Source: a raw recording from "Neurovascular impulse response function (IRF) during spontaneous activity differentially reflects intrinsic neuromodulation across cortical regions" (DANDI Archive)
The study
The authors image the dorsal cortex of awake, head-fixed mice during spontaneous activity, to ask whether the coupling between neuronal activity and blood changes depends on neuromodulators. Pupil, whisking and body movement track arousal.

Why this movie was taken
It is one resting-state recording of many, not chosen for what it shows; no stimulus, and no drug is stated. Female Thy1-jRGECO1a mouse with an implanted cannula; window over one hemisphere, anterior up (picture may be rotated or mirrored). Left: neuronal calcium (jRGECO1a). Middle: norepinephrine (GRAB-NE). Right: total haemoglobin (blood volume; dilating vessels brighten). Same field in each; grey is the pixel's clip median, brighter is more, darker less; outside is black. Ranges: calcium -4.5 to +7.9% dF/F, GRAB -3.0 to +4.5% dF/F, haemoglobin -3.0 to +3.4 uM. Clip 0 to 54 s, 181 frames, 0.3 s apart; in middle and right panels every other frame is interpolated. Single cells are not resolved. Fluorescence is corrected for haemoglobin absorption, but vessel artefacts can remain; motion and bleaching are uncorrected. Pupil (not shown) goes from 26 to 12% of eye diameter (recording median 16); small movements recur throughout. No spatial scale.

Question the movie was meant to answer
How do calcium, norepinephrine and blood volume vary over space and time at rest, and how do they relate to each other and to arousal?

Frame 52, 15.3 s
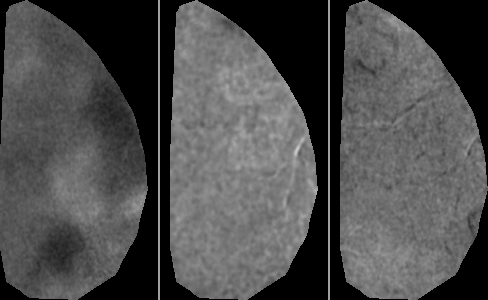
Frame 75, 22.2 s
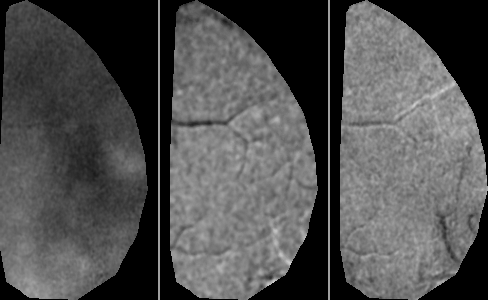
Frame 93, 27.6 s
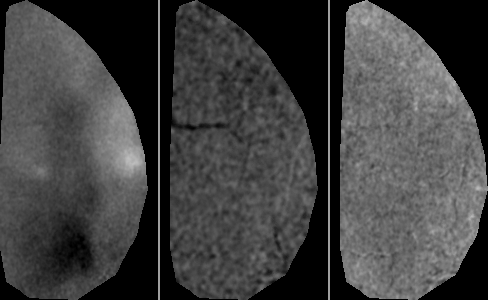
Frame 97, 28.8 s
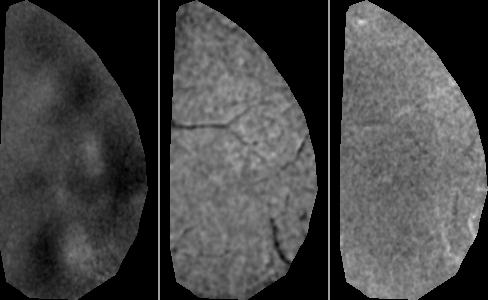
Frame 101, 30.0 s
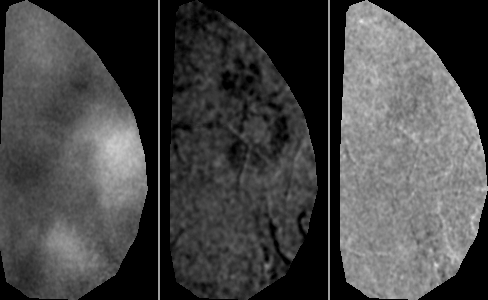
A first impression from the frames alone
One posterior territory repeatedly drops far below its median as a unit, and the drops deepen as arousal falls. Seen: a compact patch at nearly the same place darkens at 15.3, 18.3, 27.6, 31.8, 35.4, 41.4, 46.8 and 52.2 s, with recovery between. A milder dark patch lies there at 9.0 s, so my 'none before 15 s' depends on threshold, and gradual deepening is possible. Known: decay from a burst only returns calcium to baseline. Inference: tonic firing is withdrawn from one area, like a local off-period, as the pupil constricts in an awake animal. Thalamic withdrawal and local inhibition are both open. Grey is relative to the clip median, so 'silence' means a relative drop.

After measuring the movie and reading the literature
Visual area of mouse cortex repeatedly dims
In one resting mouse whose arousal was falling, a round patch at the back of the cortex, probably primary visual cortex, briefly dropped in neuronal calcium about 18 times in 54 seconds; it brightened about as strongly, did the same in all four other calcium movies opened, and its drops reached lower late in the clip mainly because its resting level sank.

What cannot be tested comes first: there are no spikes, field potentials, retinotopy or eye video, so whether this is a local off-period, and what drives it, is open.

What is seen: a round territory at the back of the hemisphere, in the position of primary visual cortex, goes dark as a unit. It stands below its ring at 9 of 9 checked times, and none of 268 disc positions elsewhere gives more dark frames. There are 18 drops below -2.5 % in 54 s, each 0.3-0.9 s long. Local haemoglobin does not match at zero lag and follows by about 1.2 s.

It is not a one-way switch-off. Bright and dark maps mirror each other (r -0.90). Dark frames do outnumber bright ones, 19 to 8 in ring contrast, but re-centring on the later median gives 12 to 8, and patch swings beyond 2 % are 23 dark to 19 bright. Spectrum-matched surrogates dip as deep in all 7 territories of 5 movies, a test weakened by display clipping. Lateral cortex falls as far.

The deepening is mainly a sinking level. Minima track pupil over the clip (rho 0.72) but not after 14 s, and trend-removed dip frequency is flat. Yet the fall is not purely cortex-wide: the patch loses 4.3 %, the rest 2.6 %, and minima with the rest regressed out still track pupil here (rho 0.50), in the same mouse's other resting movie (0.50) and on one side of another mouse (0.54; other side borderline). They do not in the blockade movie or in 16137779, where one side reverses late. This partly favours the first reader.

Dips recur in 4 of 4 other calcium movies, weakly in one, including the same mouse at larger pupil and under noradrenergic blockade, so neither this clip's very small pupil nor intact noradrenergic signalling is needed for dips as such.

The excerpt begins in an arousal burst, the median sets zero, every third frame is kept and the deepest frames are clipped: together these shape the trend, dip timing and depth, but not the patch itself.

The nearest paper opened (PMC11209646) already reports cortical activity, V1 included, rising and falling with pupil; lower LGN firing at constriction and local slow waves at low vigilance are also known. Only the single, compact calcium dips are left as description. The source paper was not found, so only its abstract was checked.

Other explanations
1. Local off-periods in drowsiness or light NREM, by thalamic withdrawal or inhibition. Seen: pupil 26 to 12 %, NE mean from +1.97 to about -0.4 %, area-specific pupil link in some movies. Known: local slow waves at low vigilance, lower LGN firing in quiet wakefulness. Against: no excess deep dips over surrogates (with the clipping caveat), near-symmetric swings, dips at pupil 33-41 % in the same mouse (pupil scales may not compare between sessions), small movements persist. Untested without electrophysiology; about 20 %. Off-periods near 0.1 s are not resolved by jRGECO at 0.3 s.
2. Haemoglobin or vessel artefact: about 3 %. Local haemoglobin is unrelated at zero lag and peaks 1.2 s later (r 0.24-0.46); no patch in haemoglobin or GRAB maps at dark frames. Against my reading: the calcium patch's lateral edge is notched by vessels, and local GRAB correlates with it (late zero-lag r 0.16-0.47), but by under 0.1 %.
3. Bleaching or median reference: neither makes 0.3 s dips. The median shifts the zero and accounts for much of the one-sided look. Bleaching could add to the trend; 16137805 recovers with pupil.
4. Motion: smooth area, not edge pairs; larger movement goes with shallower minima in the main clip (rho 0.43, p 0.03), and strongly in 16137872 (0.78/0.81), so pupil and movement cannot be separated there.
5. Blinks, squint or gaze changes: could give bilateral V1 changes. Untested; up to 10 % as a contributor. Contributors overlap.

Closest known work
Nearest: PMC11209646 (opened passages): widefield voltage in spontaneously behaving mice; cortical activity, V1 included, correlates positively with pupil, and it cites increased low-frequency oscillation at constriction. Same: level falls with pupil. Differs: voltage, averaged correlation maps. Left as new: only the description of single, compact, sub-second calcium dips of the V1 territory.
PMC5883328 (opened): V1 depolarises then hyperpolarises with arousal, barrel cortex only hyperpolarises. Same: area-dependent arousal effects. Differs: running-driven filters; its barrel sign does not match the positive pupil relation of barrel minima here.
PMC8152899 (opened): LGN relay cells fire less in quiet wakefulness (20.1 to 6.2), with constricted pupil and 3-6 Hz V1 LFP. Differs: thalamic units.
PMC4686423 (opened): local slow waves in low vigilance; TRN-induced off-periods average 122 ms. Differs: induced, electrical.
PMC10089924 (opened): NE, astrocytes and low-frequency synchrony in visual cortex. Differs: LFP, astrocytes.
PMC7758068 (opened): head-fixed mice often sleep, eyes open, with large blood-volume rises; here mean haemoglobin goes only from -0.43 to +0.41 uM.
None of the passages read reports these dips as counted here; full papers were not read.

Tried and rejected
Depth tracking pupil within the later clip: not found after 14 s. Unusually deep dips: none over surrogates in 7 territories, though clipping weakens this test; an earlier run put 16137872 right slightly beyond the surrogate median (-5.61 against -5.00), p 0.17 on retest. My first reading that the fall is simply cortex-wide: corrected, the patch falls more. Haemoglobin and GRAB crosstalk: too small or wrongly timed. Cannula or one-window effect: unlikely, since in 16137872 left and right co-vary (r 0.92, 0.68 without the global mean). My summary map of the mutant-sensor movie used the wrong colour range and is not used.
Could processing make it? Median subtraction creates the apparent excess of dark frames in part; contrast limits clip the deepest; taking every third 10 Hz frame can alias faster rhythms (3-5 Hz) into apparent dip timing and duration; the 54 s excerpt happens to start in an arousal burst, which sets the trend. Smoothing (0.8-1.5 px) cannot make a 50-px patch, and calcium frames are not interpolated.

